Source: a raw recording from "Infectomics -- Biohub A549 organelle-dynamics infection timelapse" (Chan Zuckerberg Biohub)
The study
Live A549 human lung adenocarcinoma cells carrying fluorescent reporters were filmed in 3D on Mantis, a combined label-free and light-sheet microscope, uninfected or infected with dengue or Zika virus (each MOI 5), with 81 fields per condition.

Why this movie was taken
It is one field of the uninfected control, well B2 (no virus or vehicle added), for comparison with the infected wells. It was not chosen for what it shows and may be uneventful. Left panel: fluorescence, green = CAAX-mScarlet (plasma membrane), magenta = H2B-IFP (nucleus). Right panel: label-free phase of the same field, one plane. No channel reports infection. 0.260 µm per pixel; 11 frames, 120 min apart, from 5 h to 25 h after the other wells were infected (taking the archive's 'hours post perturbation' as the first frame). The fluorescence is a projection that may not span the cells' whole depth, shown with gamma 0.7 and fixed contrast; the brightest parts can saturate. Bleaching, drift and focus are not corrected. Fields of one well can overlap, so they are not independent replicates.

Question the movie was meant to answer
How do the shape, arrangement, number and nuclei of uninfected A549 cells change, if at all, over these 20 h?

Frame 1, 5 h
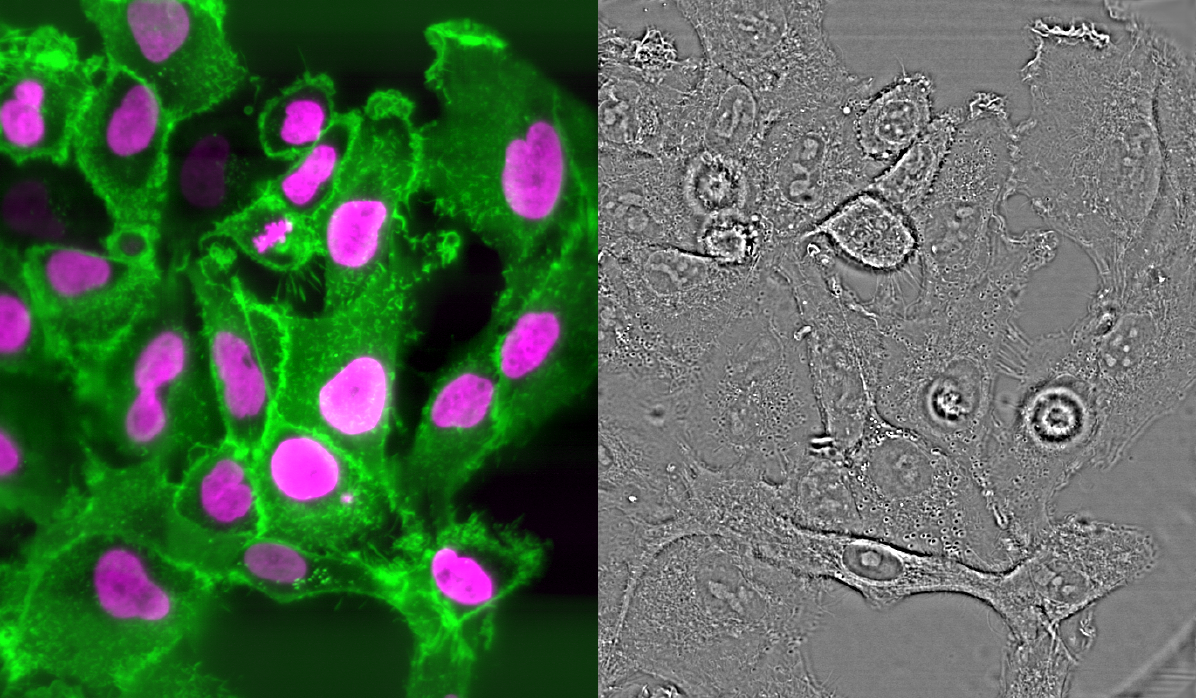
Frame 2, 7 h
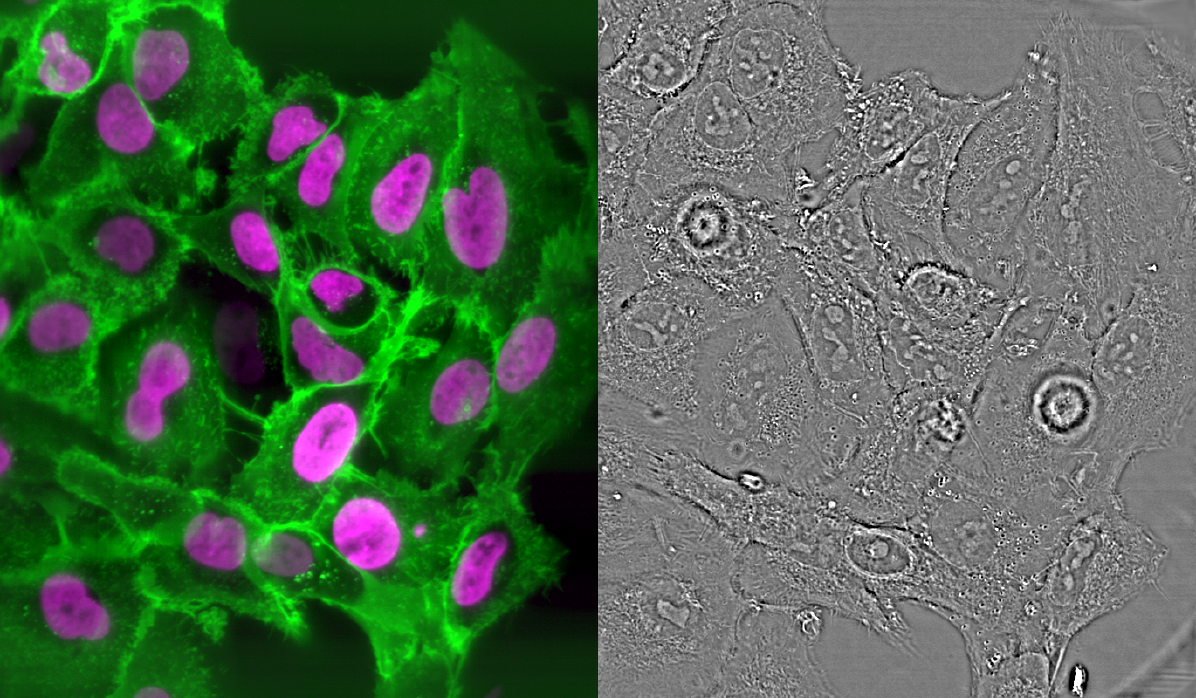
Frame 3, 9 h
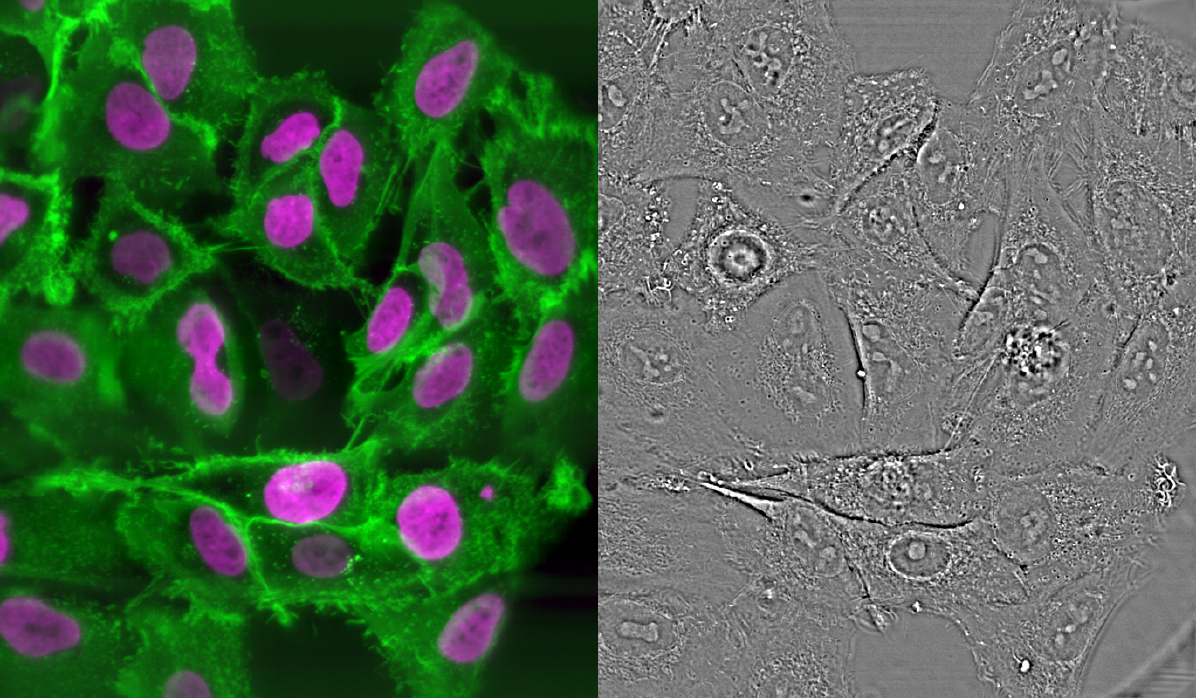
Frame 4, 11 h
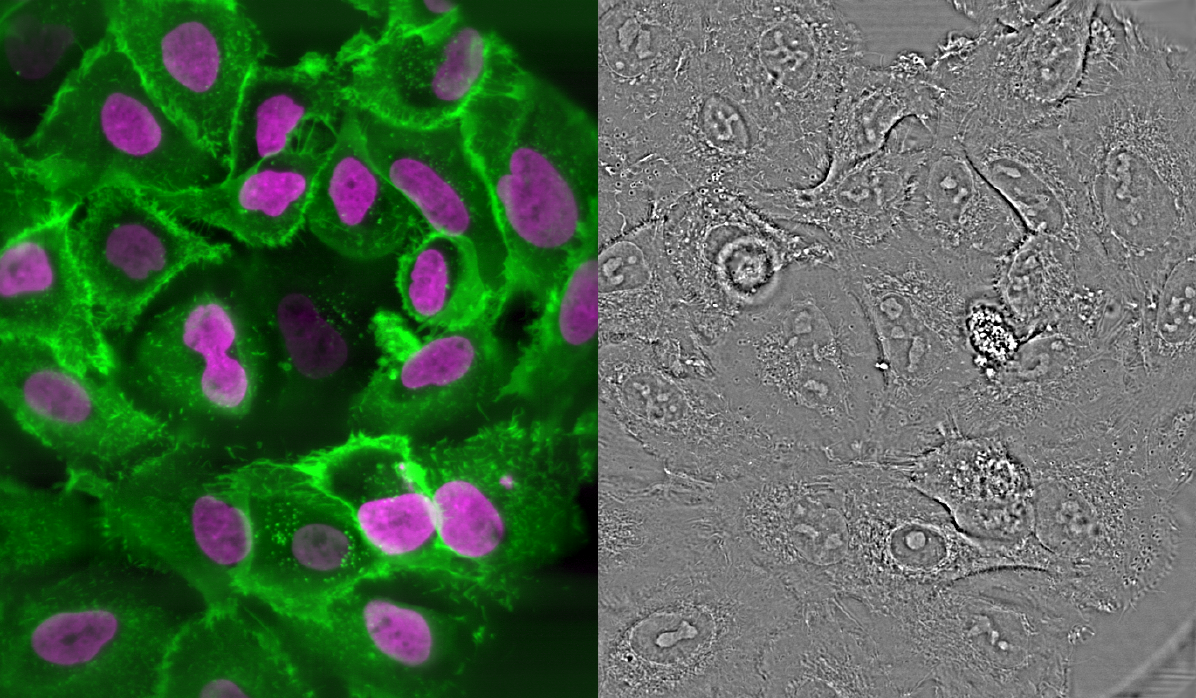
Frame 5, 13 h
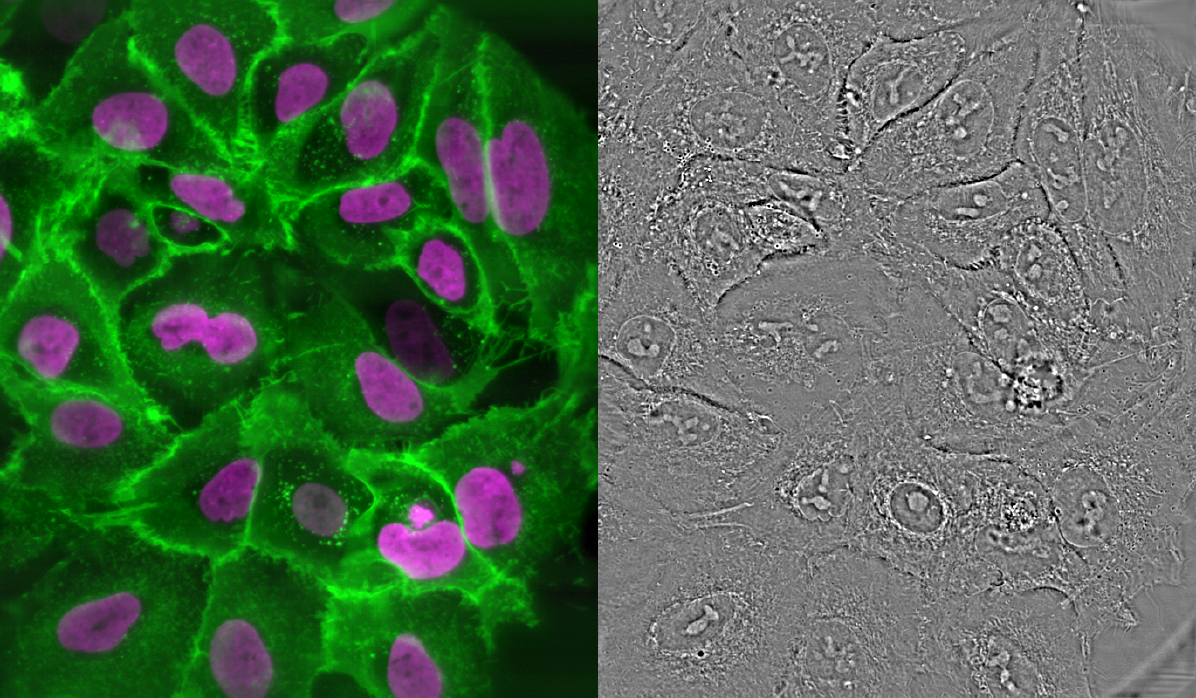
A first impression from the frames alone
Probable long-lived engulfed body: an H2B fragment travels inside a granular clump and the host nucleus bends around it. Seen: a rounded phase body overlies this nucleus at 5 h and becomes granular. H2B specks show at 11 h and a compact ragged H2B fragment at 13 h. Fragment and clump then move together to 25 h, while the host nucleus turns kidney-shaped, then hooked, with the concavity toward the fragment; the fragment dims late. Known: host nuclei in cell-in-cell structures are often crescent-shaped. Inference: a healthy-looking carcinoma cell may have taken up a dying or dead neighbour and be digesting it over more than 10 h. It matters for the infected wells, where such uptake could be mistaken for virus-induced nuclear fragmentation.

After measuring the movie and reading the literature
Cancer cell appears to swallow a corpse
In 1 cell of an uninfected culture, a clump that looks like the remains of a dead cell, with its own patch of DNA-packaging protein, stays for 12 hours in a notch of a living lung cancer cell's nucleus and ends up ringed by membrane, probably because the cell swallowed it, although entry, sealing and digestion were not tested.

Not tested, and decisive: whether the membrane closes in 3D, how the clump entered, whose chromatin it holds, and whether it is digested. These need the z-stack, faster imaging and lysosomal or pH markers.

What is seen is one event in one uninfected A549 cell. A granular body overlies a smooth oval nucleus at 5-9 h (solidity about 0.985). It was followed by eye across large steps, so its identity before 11 h is inferred. H2B specks appear in the clump at 11 h, and from 13 h a compact, ragged H2B fragment. In 7 of 7 frames to 25 h fragment and clump lie within 2.6 um. The nucleus bends to solidity 0.90 at 19-23 h, its notch centred on the fragment in 5 of 5 frames from 17 h. It is nearly unbent at 15 h, and such bending is not rare in this field.

A CAAX ring, not noted by the first reader, surrounds the fragment. At 23-25 h it covers 94-100% of angles, and 86-94% in the overlapping field, with no random centre as high. Earlier it is weak: over all frames from 13 h it passes the random 95th percentile in 5 of 7 and 4 of 7. One nearby clump has neither H2B nor ring, but its position inside or outside a cell is unknown.

The fragment loses half its H2B signal from 13 to 25 h, its host and the field about a quarter. That fits digestion, but saturation and depth leave it open.

The overlapping field B2_006006 shows the same event, except one 23 h value I attribute to a misplaced aperture. It is confirmation, not replication. In 4 further movies I recognised no second event on a limited screen.

Projection could make an open pocket look closed and could alter brightness. It is unlikely to make clump, fragment and notch move together for 12 h in two acquisitions. No averaging was involved; excerpting at 2 h hides the entry.

Uptake of a dead remnant is the best account (about 0.75). An open surface pocket or host-derived chromatin remain; the 11 h strand touching the host nucleus favours the latter, its appearance as separate specks in the other field does not.

No paper accompanies the record. The nearest one opened, PMC7864402, already shows adherent cells engulfing dead cells with crescent host nuclei. What is left is a single A549 time course. Whether similar events confuse readings of infected wells was not shown here: none was found in the two infected movies.

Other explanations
1) Remnant in an unsealed pocket of the upper surface (about 0.12). For: it appears to have begun above the cell; a projection cannot show closure. Against: 12 h co-movement, notch, and ring distinct from the cell border; the 1 comparison clump in the field shows no H2B and ring coverage 0.08-0.33, though it was not shown to be outside a cell and may have had no chromatin. 
2) Host-derived chromatin: herniation, ruptured micronucleus (about 0.10). For: the 11 h strand meets the nuclear edge in the main movie; host H2B loss cannot be tested against bleaching and depth. Against: only separate specks in B2_006006 at 11 h; fragment brighter and rougher than the host and granular in phase; a clump precedes it if its identity holds. 
3) Classical entosis of a live cell (about 0.03). Against: no intact inner cell or round inner nucleus is seen; entry could have fallen between frames. 
4) Pure projection overlap or display artefact for the association: very unlikely after 12 h of co-movement in two acquisitions; for the dimming it remains open.

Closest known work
Nearest: PMC7864402 (opened, a check, passages): adherent cells of five normal tissue lines, including the BEAS-2B bronchial line, engulf added heat-killed cells of the same line, and the host nucleus deforms progressively to a crescent. Same geometry; differs in that dead cells were added and stages were ordered from different cells. Left as new: only one spontaneous-looking A549 example followed over time, with a CAAX outline. 
PMC8325834 (opened): BEAS-2B and three other lines engulf heated leukocytes. PMC9632905 (opened): live imaging of engulfment by MCF-7 tumour cells, degradation about 7 h; here cargo persists at least 12 h. PMC5505699 (opened): mitosis-driven entosis in adherent cells, inner corpse shrinks over time. PMC7502055 (opened): micronuclei in HeLa-H2B-GFP mostly persist, rarely degrade; bears on the host-chromatin rival. PMC9102690 (opened): entosis review, no A549 passage returned. Not opened, search openings only: PMC6695441, PMC7448217, PMC7648987.

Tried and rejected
Valley watershed in a check merged host and neighbour at 11-13 h (561-614 um2) and undersegmented the fragment at 13 h; replaced by checks. Separation at 23 h failed in a check. The ring test of a check was repeated with equal recentring for target and random points, which weakened the 13-19 h frames. Host H2B loss as a test of self-derived chromatin dropped, since intensity falls field-wide. H2B in the body at 5-9 h not decidable: the host nucleus overlies it and is saturated at 5-7 h. Not done: re-measuring B2_006006 at 23 h, ring tests on more comparison clumps, a z-stack test (not available).

